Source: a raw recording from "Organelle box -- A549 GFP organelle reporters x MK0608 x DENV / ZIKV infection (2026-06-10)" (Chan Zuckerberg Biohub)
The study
Live human A549 lung adenocarcinoma cells carrying one GFP organelle marker and one mCherry virus reporter are filmed with or without dengue or Zika virus, and with MK-0608 (an inhibitor of viral genome replication) or its solvent DMSO.

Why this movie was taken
It is one field of many, from the uninfected DMSO control (well 02); companion movies show uninfected cells with 30 µM MK-0608 and Zika-infected cells with either treatment. Fields of one well may overlap. Nobody chose it for what it shows. Top left: GFP-G3BP1, a stress granule marker (maximum projection, perhaps not the cells' whole depth). Top right: label-free phase, one plane. Bottom left: mCherry pAL17, a Zika translocation sensor; from general knowledge, such sensors are anchored in the endoplasmic reticulum and move into the nucleus once cut by the viral protease. Bottom right: merge, GFP green, mCherry magenta. Spinning-disk confocal, 0.352 µm per pixel; four frames, 0, 6, 12 and 18 h after the first; no printed clock. Gamma 0.7, fixed contrast, bright parts may saturate; bleaching, drift and focus uncorrected. Cells may move, divide or detach unseen between frames.

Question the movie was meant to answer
Without virus or inhibitor, how are G3BP1 and the sensor distributed, and do they or the cells change over 18 h?

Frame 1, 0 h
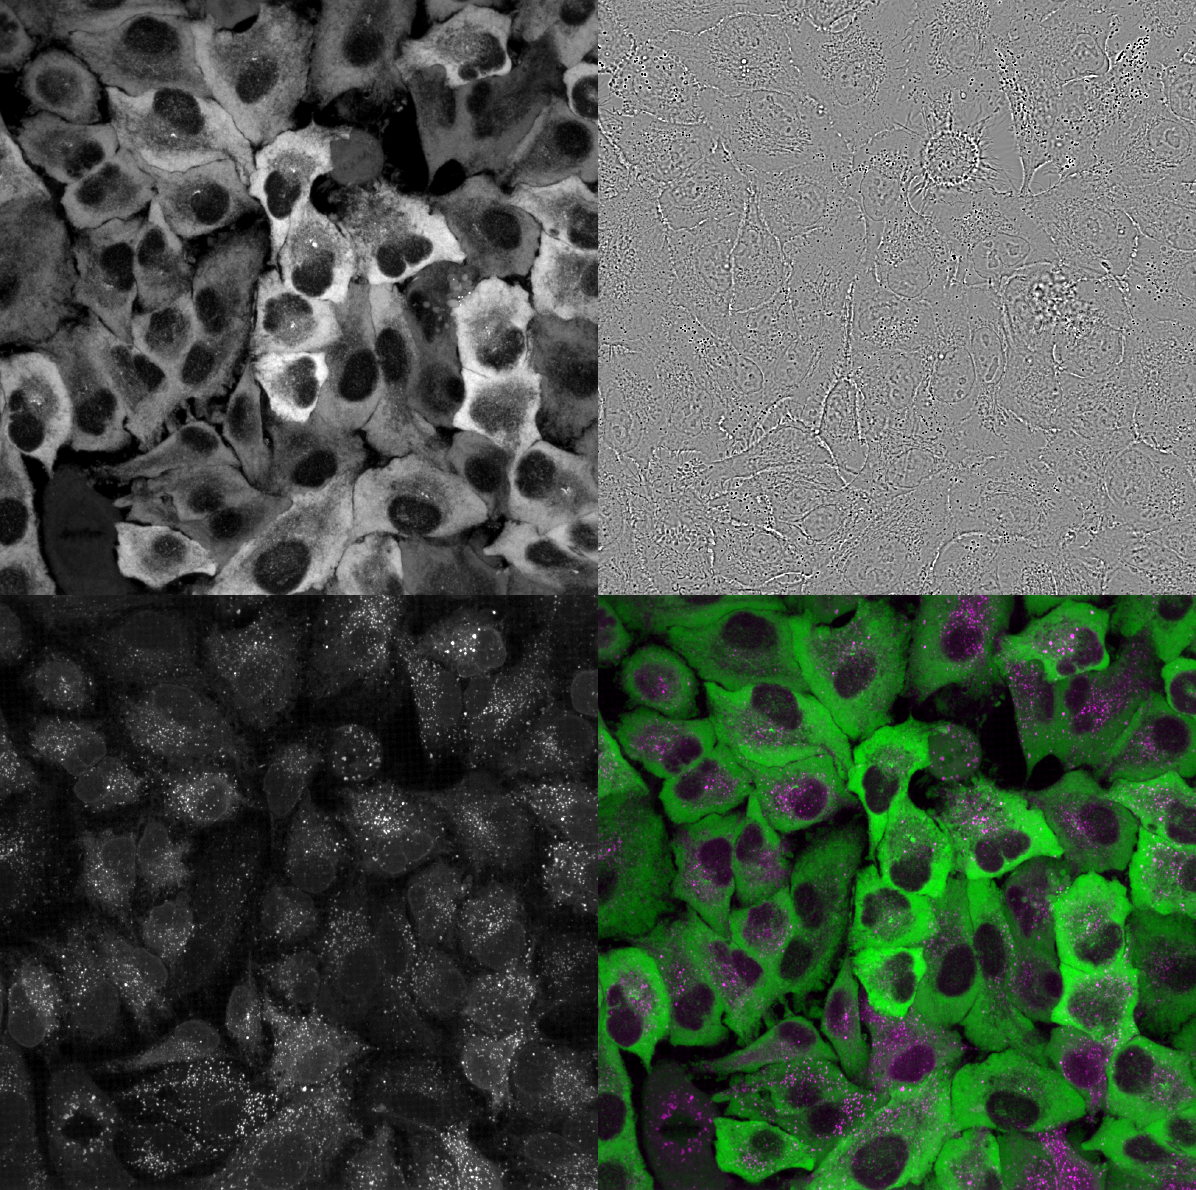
These A549 cells form a nearly confluent epithelial-like sheet and report on two systems. G3BP1 is an RNA-binding protein that is normally dispersed in the cytosol; when stress stalls translation and releases mRNA from polysomes, it condenses with that RNA into stress granules. The sensor should stay tethered to the ER unless a viral protease frees it to enter nuclei. With neither virus nor inhibitor, this well shows how both behave by default.

The cells look largely unstressed: G3BP1 fills the cytoplasm smoothly and is largely excluded from nuclei. Its level varies severalfold between neighbours, probably from uneven transgene expression. A few cells hold small bright specks beside the nucleus, too sparse to suggest a full granule response. The sensor forms many cytoplasmic puncta, with faint nuclear rims in some cells that fit ER anchoring. The puncta may be aggregates or lysosomes, where mCherry resists degradation. Most nuclei, not just a few, carry weak diffuse sensor signal above the cell-free gaps, strongest in sensor-rich cells, so the baseline is not zero; free mCherry or overlying ER could supply it.

The population is cycling: one large, G3BP1-dim cell excludes G3BP1 from a thin central bar about 16 µm long, evidently a metaphase plate, while the sensor is excluded from a wider oval that probably includes the spindle and is ringed by puncta. Another cell has rounded up on retraction fibres and shows no nuclear shadow, which favours mitosis over detachment, though no plate is clear. A blebbed cluster elsewhere suggests a cell dying or already dead.

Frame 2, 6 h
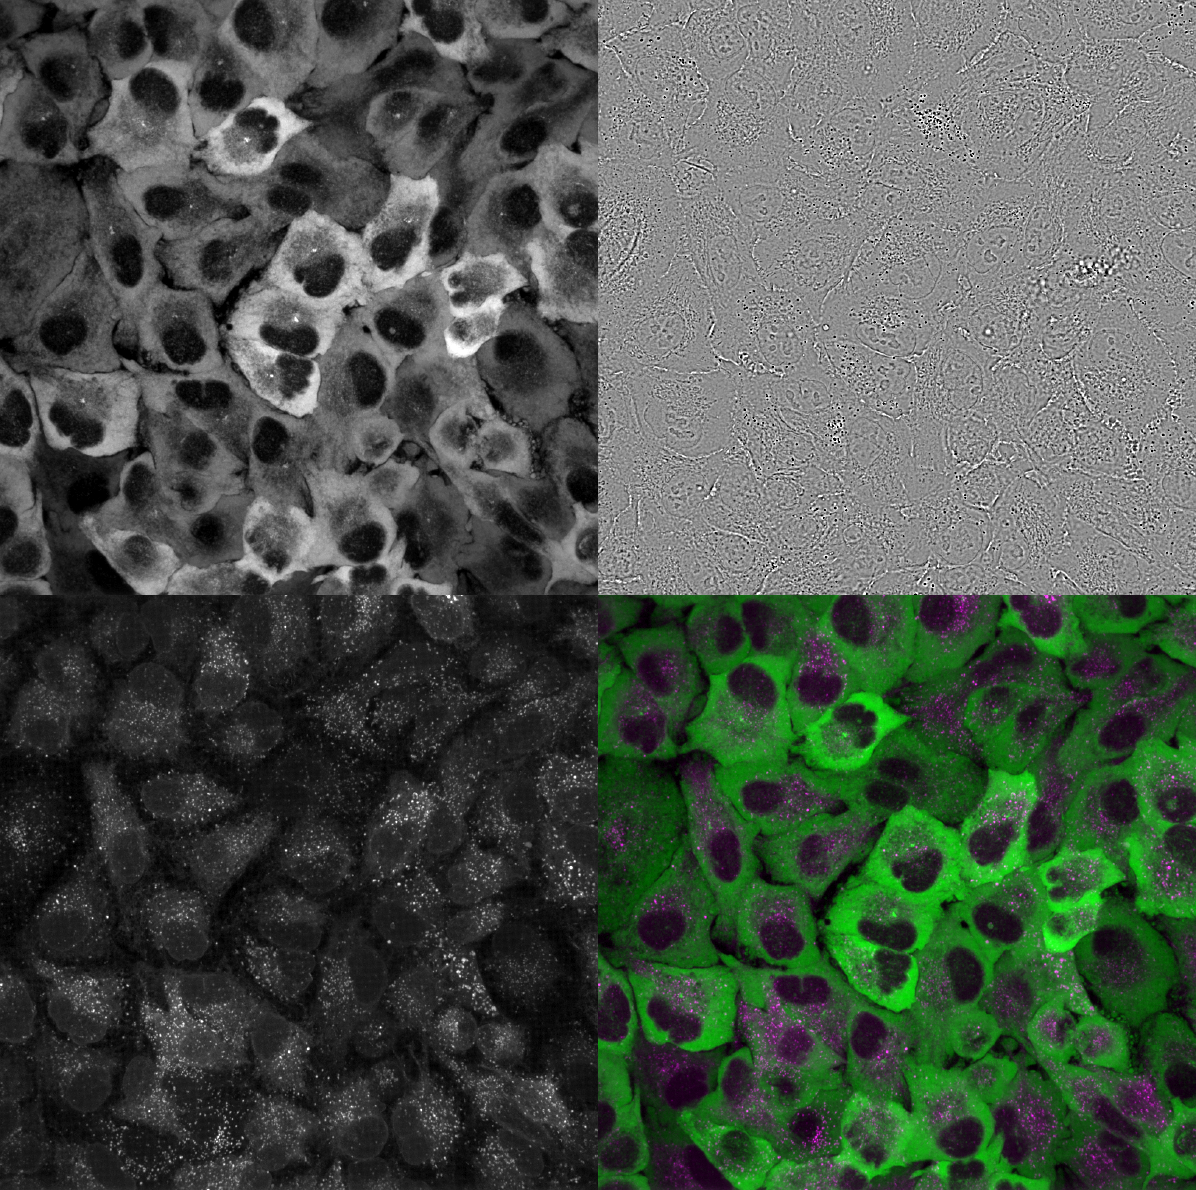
The sheet keeps growing and rearranging without a stress response. Cells have spread or moved into the gap beside the rounded cell, and most neighbours have shifted enough that 6 h is too long to follow every one. The rounded cell has gone; two G3BP1-dim nuclei lie pressed together near its place, so it probably went through mitosis and respread rather than died. No G3BP1-free gap separates the two nuclei and their cytoplasm looks continuous, so they may be sisters with a tight border or one binucleate cell whose cytokinesis failed. The metaphase plate is gone too, and dim interphase cells nearby may be its daughters. Elsewhere two small rounded cells of equal G3BP1 level abut at a narrow contact, as recently divided sisters would. The blebbed material persists in more compact form, supporting a dead cell or debris.

G3BP1 remains smoothly cytosolic. Several bright cells still hold only one or two specks, some in the notch of a bean-shaped nucleus, where the centrosome usually sits. That location and their sparseness suggest overexpressed protein collecting there rather than scattered stress granules, though this is a guess.

The sensor keeps its cytoplasmic puncta, often clustered beside nuclei, and most nuclei remain weak, giving no sign of widespread release into them.

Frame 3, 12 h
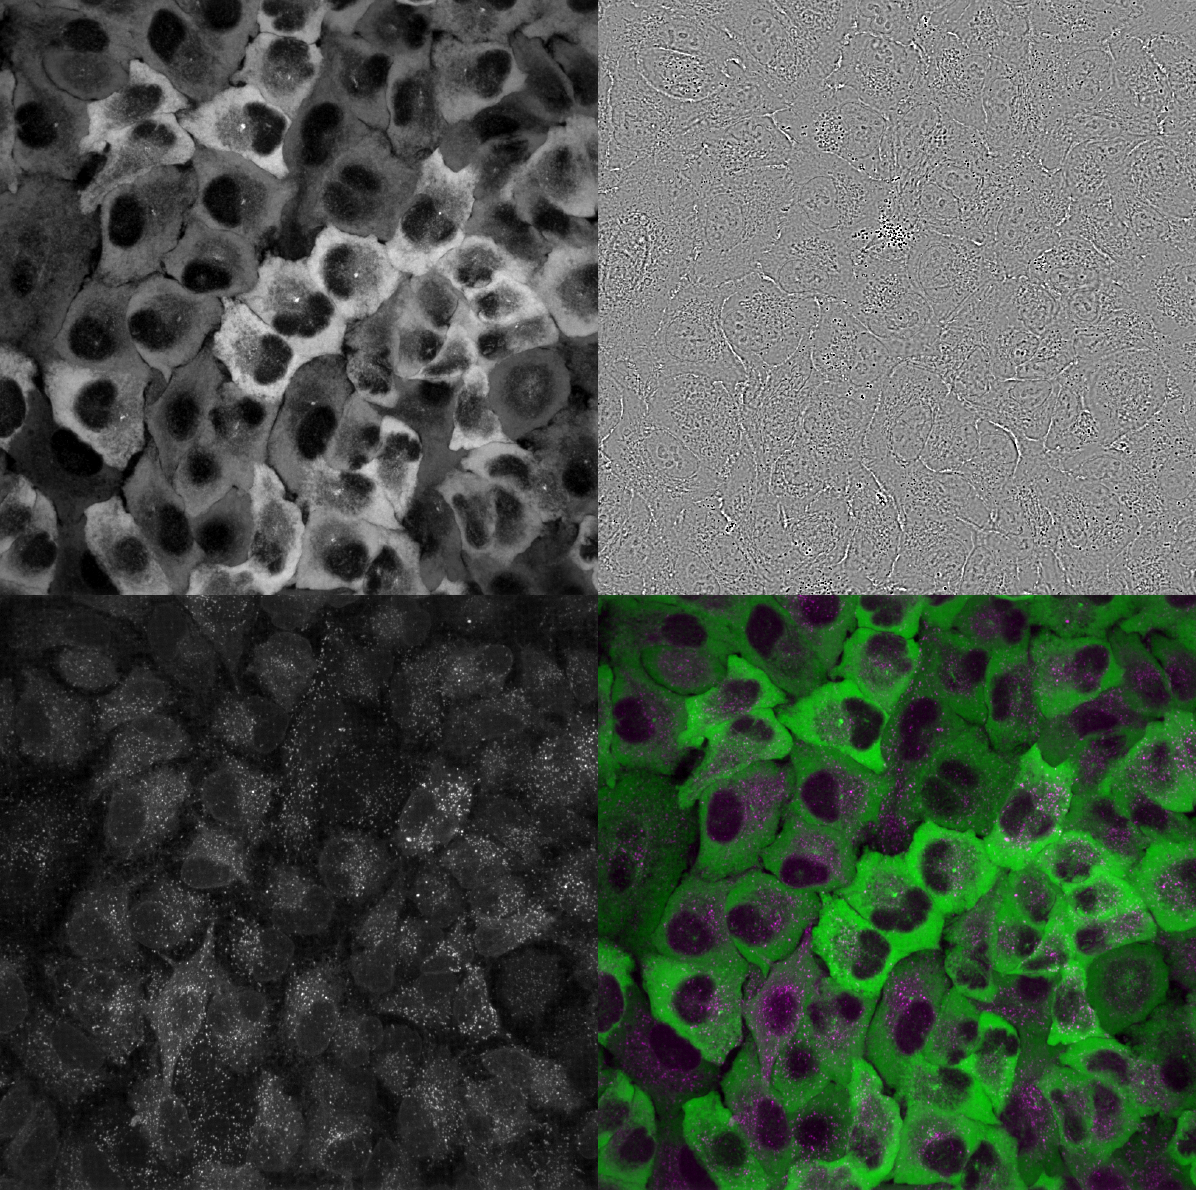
The sheet keeps packing together without switching on a stress response. Three G3BP1-bright neighbours stay joined in the same order while moving as a group, each with a nuclear-notch or juxtanuclear speck. That persistence supports a stable local accumulation over acute stress granules, which would scatter through the cytoplasm. To their side, a compact bright pair present at 6 h appears replaced by several smaller, closely apposed cells, suggesting spreading, migration or division. The blebbed material is no longer seen nearby; it was shed, engulfed or lies outside the single phase plane. The paired dim nuclei still lie pressed together inside one outline, which strengthens the case for a binucleate cell.

A G3BP1-dim cell that was spread, with a sharp nuclear shadow, has rounded. That shadow is lost: G3BP1 reaches its cytoplasmic level at the cell's centre and is only partly reduced in a broad ring around it. The cell is probably entering mitosis as its nuclear envelope breaks down, though no chromosome plate is resolved. A second dim cell has become a compact oval with a strong phase border and only a faint shadow, so it may be rounding too.

The sensor remains punctate. Its bright puncta are weaker while the field's total signal holds, so bleaching alone explains this poorly; focus blur or fewer bright puncta are alternatives. One elongated, sensor-rich cell has diffuse signal over its nucleus, about as strong as in the most sensor-rich cell at 0 h; without virus, this probably reflects high expression or overlying ER, a background for judging true cleavage.

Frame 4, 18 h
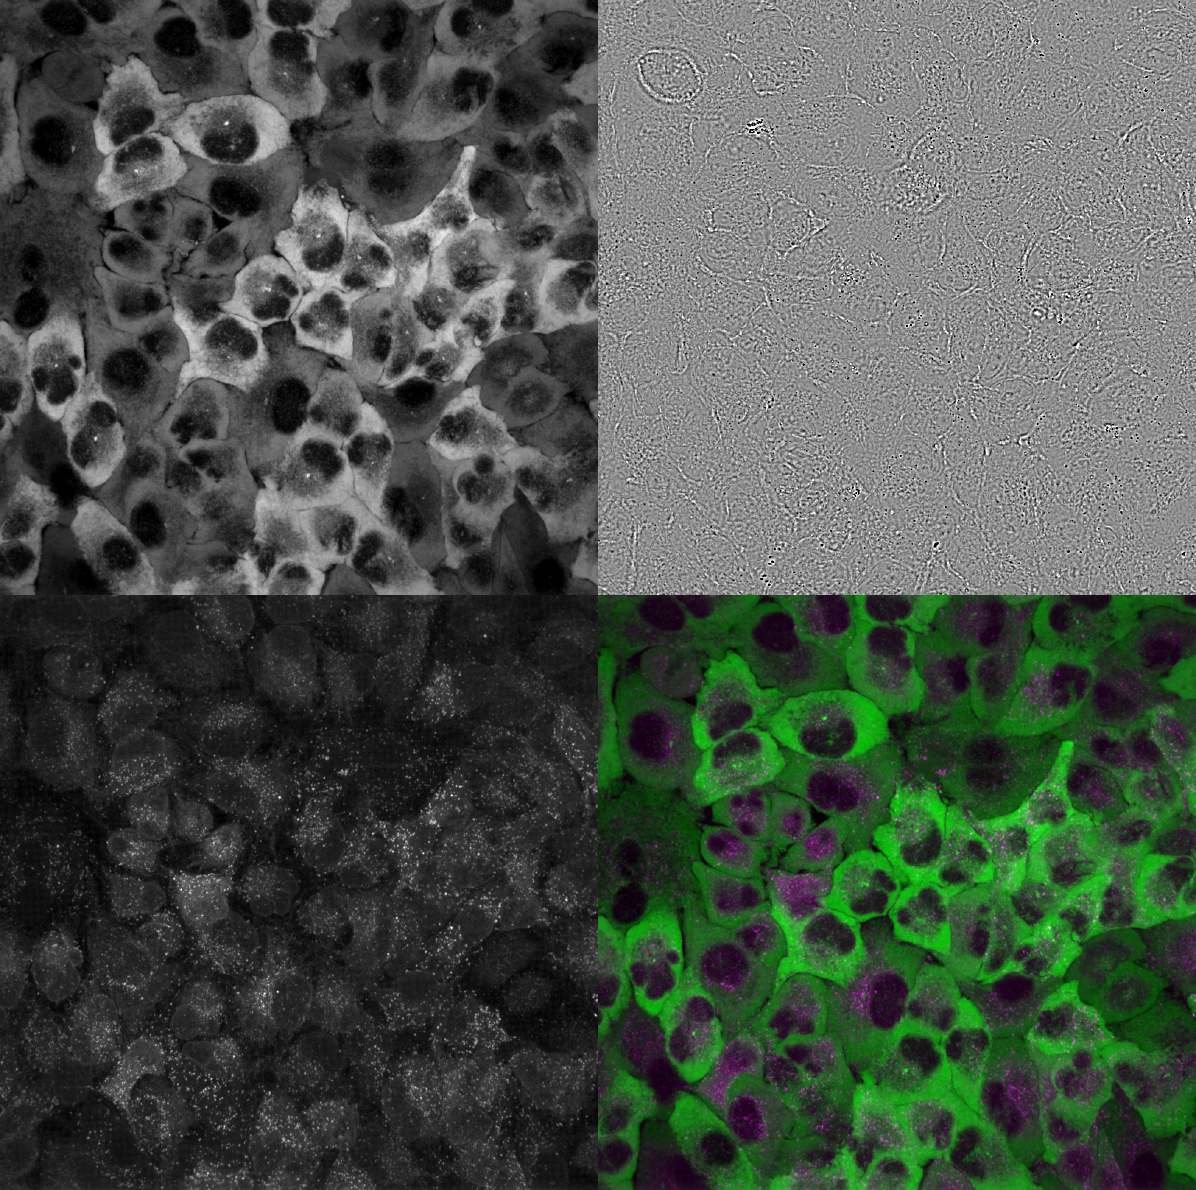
The uninfected sheet ends the 18 h still proliferating and packing more tightly, with no stress granule response. Where a few larger G3BP1-moderate cells lay, a cluster of about five compact cells now meets at narrow gaps, and the G3BP1-bright trio has become a larger bright group. Division probably contributes to both, though migration keeps lineages uncertain. The cell that had rounded at 12 h is replaced by two smaller, equally G3BP1-dim cells, supporting mitosis. The oval dim cell near one edge is now rounder inside a strong phase outline; it excludes G3BP1 from a short central bar and the sensor from a small gap, so it is probably in mitosis with condensed chromosomes. The paired dim nuclei remain side by side in one broad cytoplasm, as at 6 and 12 h, so that cell is probably binucleate.

G3BP1 stays smoothly cytosolic. One bright cell appears to keep its speck in the same nuclear notch as at 12 h, again favouring a stable accumulation. Several cells have lobed or multipart nuclear shadows, including a three-part one in the compact cluster, perhaps from irregular or multiple nuclei or overlap.

The sensor stays mostly punctate. Nuclei in the compact cluster carry somewhat more diffuse signal than most, and an adjoining sensor-rich cell carries the most, while the typical nucleus has hardly changed since 0 h. Without viral protease, this probably reflects high expression, free mCherry fragments or overlying ER in thicker cells, and sets the control's background.

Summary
These A549 cells form an epithelial-like sheet in which G3BP1 should stay dispersed until stalled translation releases mRNA for it to condense with (PMC10824102), and the sensor should stay on the ER until a viral protease cuts it. Without virus, the cells mainly grew and rearranged. At 0 h the sheet was nearly confluent, with one evident metaphase cell and a rounded, probably mitotic cell on retraction fibres. By 6 h both had gone, neighbours had filled the gap, and a pair of nuclei near the rounded cell's former place shared what looked like one cytoplasm through 18 h, so this cell is probably binucleate. At 12 h another G3BP1-dim cell had rounded; by 18 h two smaller dim cells occupied its place, supporting division, and a further rounded cell showed a plate-like bar. Packing tightened, with compact clusters by 18 h, although migration leaves lineages uncertain. A blebbed cluster, probably a dead cell, compacted by 6 h and was not seen at 12 h. G3BP1 stayed smoothly cytosolic in every frame, while the sensor stayed mostly in cytoplasmic puncta, which looked dimmer later.

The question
The movie answers this partly. All four frames show G3BP1 diffuse in the cytosol and largely excluded from interphase nuclei, with only sparse specks; a Zika-infected DMSO field, by contrast, fills many cells with scattered granules by 12 to 18 h. Brief granules between frames would be missed. The sensor is mainly in cytoplasmic puncta, with weak diffuse signal in most nuclei at every time and no sustained rise in the typical nucleus; in the infected field typical nuclear signal nearly doubles. Individual sensor-rich cells stand out in control nuclei from 0 h on, and the 18 h compact cluster is also above average. Bright puncta fall by nearly half over 18 h while total signal holds, and fall similarly in an uninfected field with inhibitor, so this is not evidence of a DMSO effect; bleaching, focus and redistribution cannot be fully separated. Cells clearly move and pack, and probably divide. One field cannot show whether DMSO itself has an effect.

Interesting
1. G3BP1-bright cells often keep one or two specks beside the nucleus or in its notch, apparently including the same cell at 12 and 18 h. They could be centrosomal or aggresome-like accumulations of overexpressed protein. Confidence is moderate for persistence, low for identity. Stain γ-tubulin, vimentin, p62 and poly(A) RNA; compare endogenous G3BP1.

2. Lobed or multipart nuclear shadows recur in every frame, often in G3BP1-bright cells, and one G3BP1-dim cell keeps two paired nuclei from 6 to 18 h, perhaps after failed cytokinesis. Mitotic errors, binucleation or nuclei indented by organelles could explain them. Confidence is moderate for shape, low for cause or a link to expression. Stain DNA, lamin and membrane, film mitosis every few minutes, score against G3BP1 level, and include parental cells.

3. Uninfected nuclei carry weak diffuse sensor signal from the start, more so in sensor-rich and compact cells. Free mCherry fragments, which can enter HeLa nuclei without virus (PMC13399571), or overlying ER in thicker cells could explain it. Confidence is high that it is present, low for cause. Use z-stacks with a nuclear marker, blot for cleaved sensor, and test a protease-resistant version.

